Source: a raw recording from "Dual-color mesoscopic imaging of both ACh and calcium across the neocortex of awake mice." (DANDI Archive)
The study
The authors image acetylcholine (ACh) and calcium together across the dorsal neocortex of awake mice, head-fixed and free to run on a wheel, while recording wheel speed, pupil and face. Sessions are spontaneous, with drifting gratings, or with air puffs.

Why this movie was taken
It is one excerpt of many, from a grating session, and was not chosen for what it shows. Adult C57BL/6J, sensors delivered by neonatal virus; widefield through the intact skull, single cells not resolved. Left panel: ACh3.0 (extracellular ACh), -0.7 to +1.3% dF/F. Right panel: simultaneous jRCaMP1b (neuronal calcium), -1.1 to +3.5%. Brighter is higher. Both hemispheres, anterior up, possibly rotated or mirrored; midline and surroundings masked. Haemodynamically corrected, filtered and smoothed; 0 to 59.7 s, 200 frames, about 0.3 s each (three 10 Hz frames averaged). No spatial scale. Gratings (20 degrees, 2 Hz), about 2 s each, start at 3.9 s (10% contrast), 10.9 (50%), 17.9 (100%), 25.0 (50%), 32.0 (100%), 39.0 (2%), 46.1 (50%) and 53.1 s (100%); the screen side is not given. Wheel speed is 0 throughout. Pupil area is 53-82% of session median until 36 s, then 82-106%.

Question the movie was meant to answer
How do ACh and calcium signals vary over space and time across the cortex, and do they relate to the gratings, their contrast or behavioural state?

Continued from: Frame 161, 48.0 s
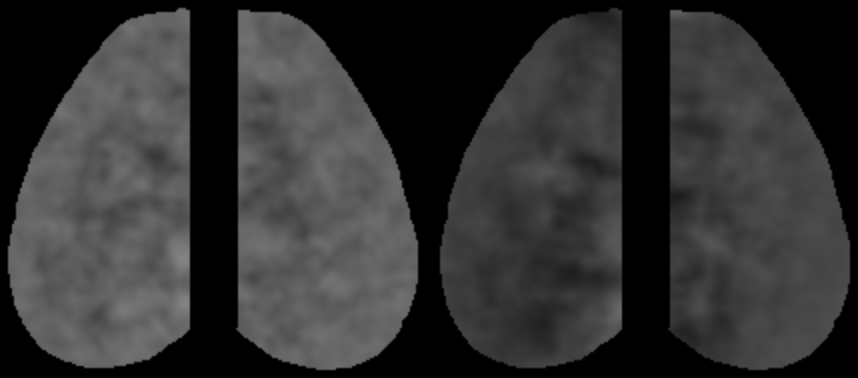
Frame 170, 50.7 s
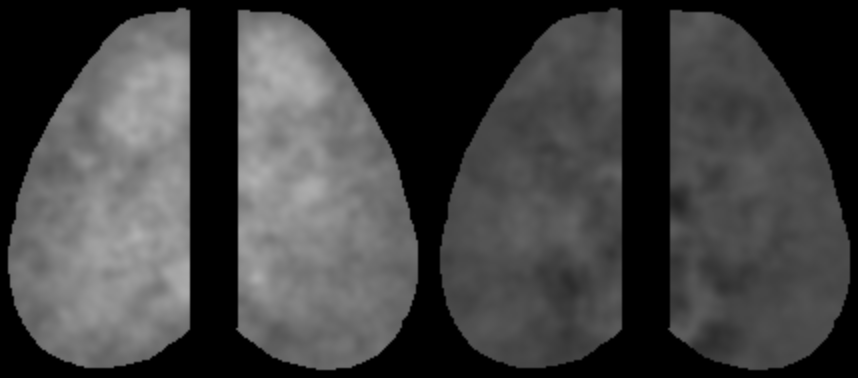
The cortex enters another large joint activation at 50.1 s, with no grating on screen. ACh stays low to moderate from 48.6 to 49.8 s, then jumps within one frame to one of its highest levels, touching the scale ceiling in medial frontal, central and posterior medial cortex of both hemispheres. Calcium jumps with it, strongest in central and posterior medial, probably retrosplenial, cortex and clearly weaker in frontal cortex, where ACh is very high. A brief arousal event probably recruits both systems. It comes about 2.0 s after grating offset, another delay that does not fit a fixed offset response. The last three bursts are each 3.6 s apart, so a slow arousal fluctuation is possible, though so few intervals could match by chance.

Before the burst, neurons in posterior cortex go through another quiet phase, deepest beside the midline on both sides at 49.2 s and wider in one hemisphere, while ACh dips only slightly there. Calcium has recovered by 49.5 s. After the peak it loses most of its rise by 50.4 s and is at baseline by 50.7 s, while a third or more of the ACh rise remains, mostly frontally and medially, so high ACh does not sustain neuronal activity.

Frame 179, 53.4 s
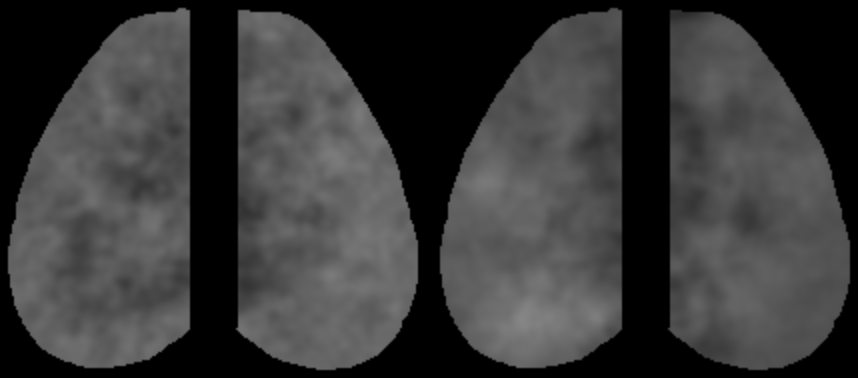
The visual cortex of one hemisphere gives its best-timed candidate response so far. By 53.4 s, about 0.3 s into the 100% grating (53.1 s), neuronal calcium has risen to about 0.8% in far posterior cortex, around the visual areas, just where it was lowest at 52.8 s, while central cortex is still near baseline. The other hemisphere's posterior cortex rises only about a third as much, as expected if the grating drives mainly one side through the crossed visual pathway, although its signals are always the smaller. Calcium also rises laterally in the same hemisphere, and earlier quiet phases lifted without a grating, so a spontaneous rebound remains possible. The first 100% grating's later posterior focus was probably partly visual too, but the second had none.

ACh follows a separate course: its burst has mostly ended by 51.0 s, both sensors dip medially at 51.3 s, and ACh sinks again in medial cortex of both hemispheres from 52.2 s. It stays low at 53.4 s without a matching posterior rise, so the calcium focus needs no ACh burst, and a shared blood-volume or motion residue is a poor explanation.

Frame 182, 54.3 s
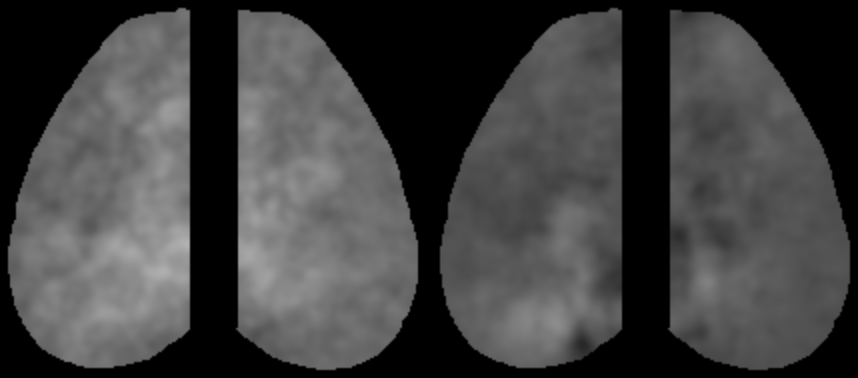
The visual cortex of one hemisphere now gives the clearest candidate response of the movie so far, within a broad joint activation. Calcium in the far posterior focus that appeared at 53.4 s reaches about 2.8% at 53.7 s, some 0.6 s into the 100% grating, and stays there at 54.0 s while central and medial activity begins to fade; a faint remnant persists at 54.3 s. The focus then stands at nearly twice the central level, whereas surges without a grating at 1.8, 34.8 and 50.1 s left this area slightly below it. The place, timing and excess make a spontaneous rebound less likely. The first 100% grating gave a smaller, later focus at the same place and the second none. The larger pupil suggests that higher arousal could have helped, but one trial cannot show this.

Basal forebrain axons probably release a bilateral ACh burst at 53.7 s, from medial frontal to posterior medial cortex, mostly gone by 54.3 s. ACh is not concentrated at the calcium focus, which began first, so it did not start the response but could have amplified it. It comes 3.6 s after the last burst, as the previous two intervals did, so it may have been due without the grating. Thin vessel-like lines in the ACh signal suggest that some blood-volume or motion residue contributes.

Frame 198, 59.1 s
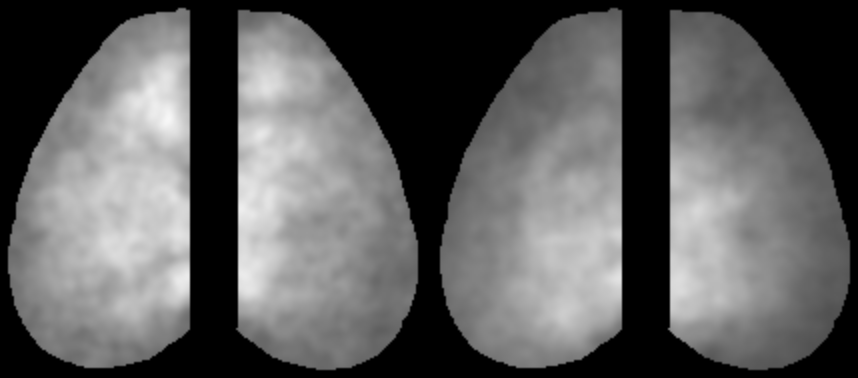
Posterior and medial cortex go quiet before the last 100% grating ends (about 55.1 s): calcium falls on both sides at 54.6 to 54.9 s. By 55.2 s the low persists only around the visual areas of the hemisphere that probably responded, while the other is at baseline. Suppression after visual drive is plausible for this one-sided part, but ACh dips faintly in the same place, so delayed stimulus-evoked blood volume could darken both sensors; gratings darken even an inert fluorophore in visual cortex in other work (PMC12119086). The similar low at 44.7 s without a grating also keeps a spontaneous quiet phase possible.

Basal forebrain axons then probably raise ACh in frontal cortex of both hemispheres, peaking at 55.5 s and persisting to 56.7 s. Calcium is raised mainly beside the posterior midline at 55.5 to 55.8 s and only modestly in frontal cortex. It sinks there by 57.6 s, and medial ACh is lowest at 58.2 s.

Both signals start rising at 58.8 s and surge together by 59.1 s, about 4 s after offset: ACh from frontal to posterior medial cortex, calcium in central and posterior medial cortex. This resembles the surges at 1.8 and 34.8 s and the cortical response of this mouse to an air puff, so it probably reflects spontaneous arousal without running. Shared movement residue could contribute.

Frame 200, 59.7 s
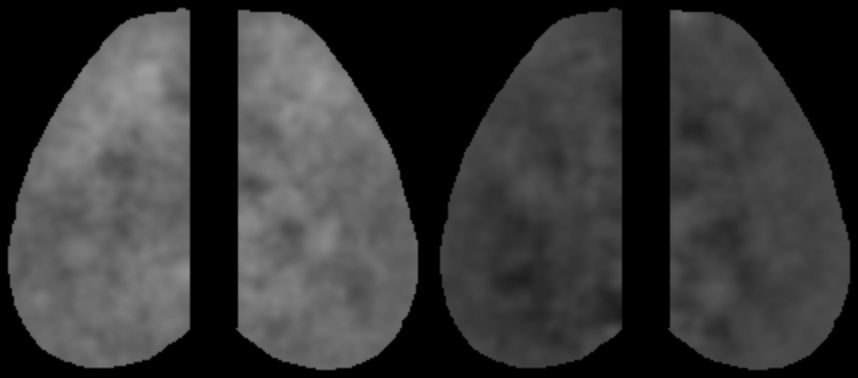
The cortex ends its joint activation within about 0.6 s, with calcium again falling faster than ACh. By 59.4 s neurons have lost most of the calcium surge in both hemispheres. By 59.7 s calcium is slightly below baseline, lowest in posterior cortex of the hemisphere that had the deeper quiet phases. ACh lingers medially at 59.4 s and is then moderate and nearly even, as acetylcholinesterase probably clears it after release stops. jRCaMP1b half-decays in about 0.5 s in visual cortex (PMC4846379), slower than the nearly 90% fall in 0.3 s here, so movement, blood-volume residue or filtering probably shaped much of this ending.

Across the movie, ACh bursts are broad, vary regionally and follow neither gratings nor contrast consistently. The larger ones usually come with a calcium surge in the same frame, but some do not (7.5, 42.9 s), and calcium can burst while ACh is at its lowest (29.7 s). Two of three 100% gratings, the first and more clearly the last, brought extra calcium around the visual areas of one hemisphere; lower contrasts did not, which is suggestive but too few trials to establish contrast dependence. Arousal probably drives many bursts, but without face data this remains unproven.

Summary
Basal forebrain axons supply ACh to the whole dorsal cortex, while sensory, motor and internal inputs drive its neurons. In this still mouse, cortical ACh repeatedly rose in brief, bilateral bursts, strongest in medial cortex. The first came at 1.8 s, before any grating; others included 8.7, 14.4, 17.7, 19.2, 21.3, 25.8, 31.5, 34.8, 42.9, 46.5, 50.1, 53.7 and 59.1 s. Deep medial ACh troughs occurred at 27.0 and 28.8 to 30.0 s.

Neuronal calcium usually surged with the larger ACh bursts, within about 0.3 s and most strongly at 1.8 and 34.8 s, but fell sooner. Sometimes the signals separated: ACh rose at 7.5 and 42.9 s with little calcium, and posterior medial calcium burst at 27.9 and 29.7 s while ACh was very low. Brief arousal, perhaps with facial twitches, probably recruited both systems in the joint events: in another recording of this mouse an air puff gave closely similar maps. Their abrupt ends suggest that filtering, movement or blood-volume residue also shaped them. Visual areas of one hemisphere gave a convincing candidate response at 53.4 to 54.0 s and a weaker one at 19.2 s.

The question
The movie answers this partly. ACh and calcium both vary mainly in broad, largely symmetrical events with changing regional weight, ACh reaching further forward (31.5, 55.5 s) and calcium further back. Calcium looks lopsided (15.0, 44.7 s) largely because posterior signals in one hemisphere swing about twice as far, a fixed difference also present in other recordings of this mouse. ACh bursts follow neither gratings nor contrast consistently: they occur before any grating, between gratings, and at variable delays. Calcium around the visual areas of one hemisphere exceeded what that imbalance predicts during the first and third 100% gratings, but not during the second or at lower contrast, so contrast dependence is suggested, not established. With a larger pupil, ACh neither stayed high nor burst from 36.6 to 42.6 s. Locomotion cannot be tested with a still wheel, and arousal remains an inference without facial data.

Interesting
1. Neurons and ACh can separate in both directions: posterior medial calcium burst at 29.7 s with ACh near its lowest, and ACh burst at 42.9 s with little calcium. Cortical networks may activate without basal forebrain release, or blood drawn in by active neurons may darken ACh3.0. Sure of the pattern, unsure of the cause. Image cholinergic axons, with an ACh-insensitive sensor as control.

2. Extra visual calcium accompanied two of three 100% gratings, both times within a broad ACh burst (19.2, 53.7 s). Arousal may gate or amplify visual drive, or the match may be chance. Fairly sure the excess is real, unsure of gating. Repeat many trials with blanks, alternate the grating side, and sort them by ACh and facial movement.

3. Four bursts from 42.9 to 53.7 s are each 3.6 s apart, about half the 7 s grating cycle. This could be a slow arousal rhythm or entrainment to the regular schedule. Low confidence: earlier spacing is irregular and the rhythm is not significant over the whole movie. Compare with jittered gratings and stimulus-free recordings, with pupil, face and respiration.

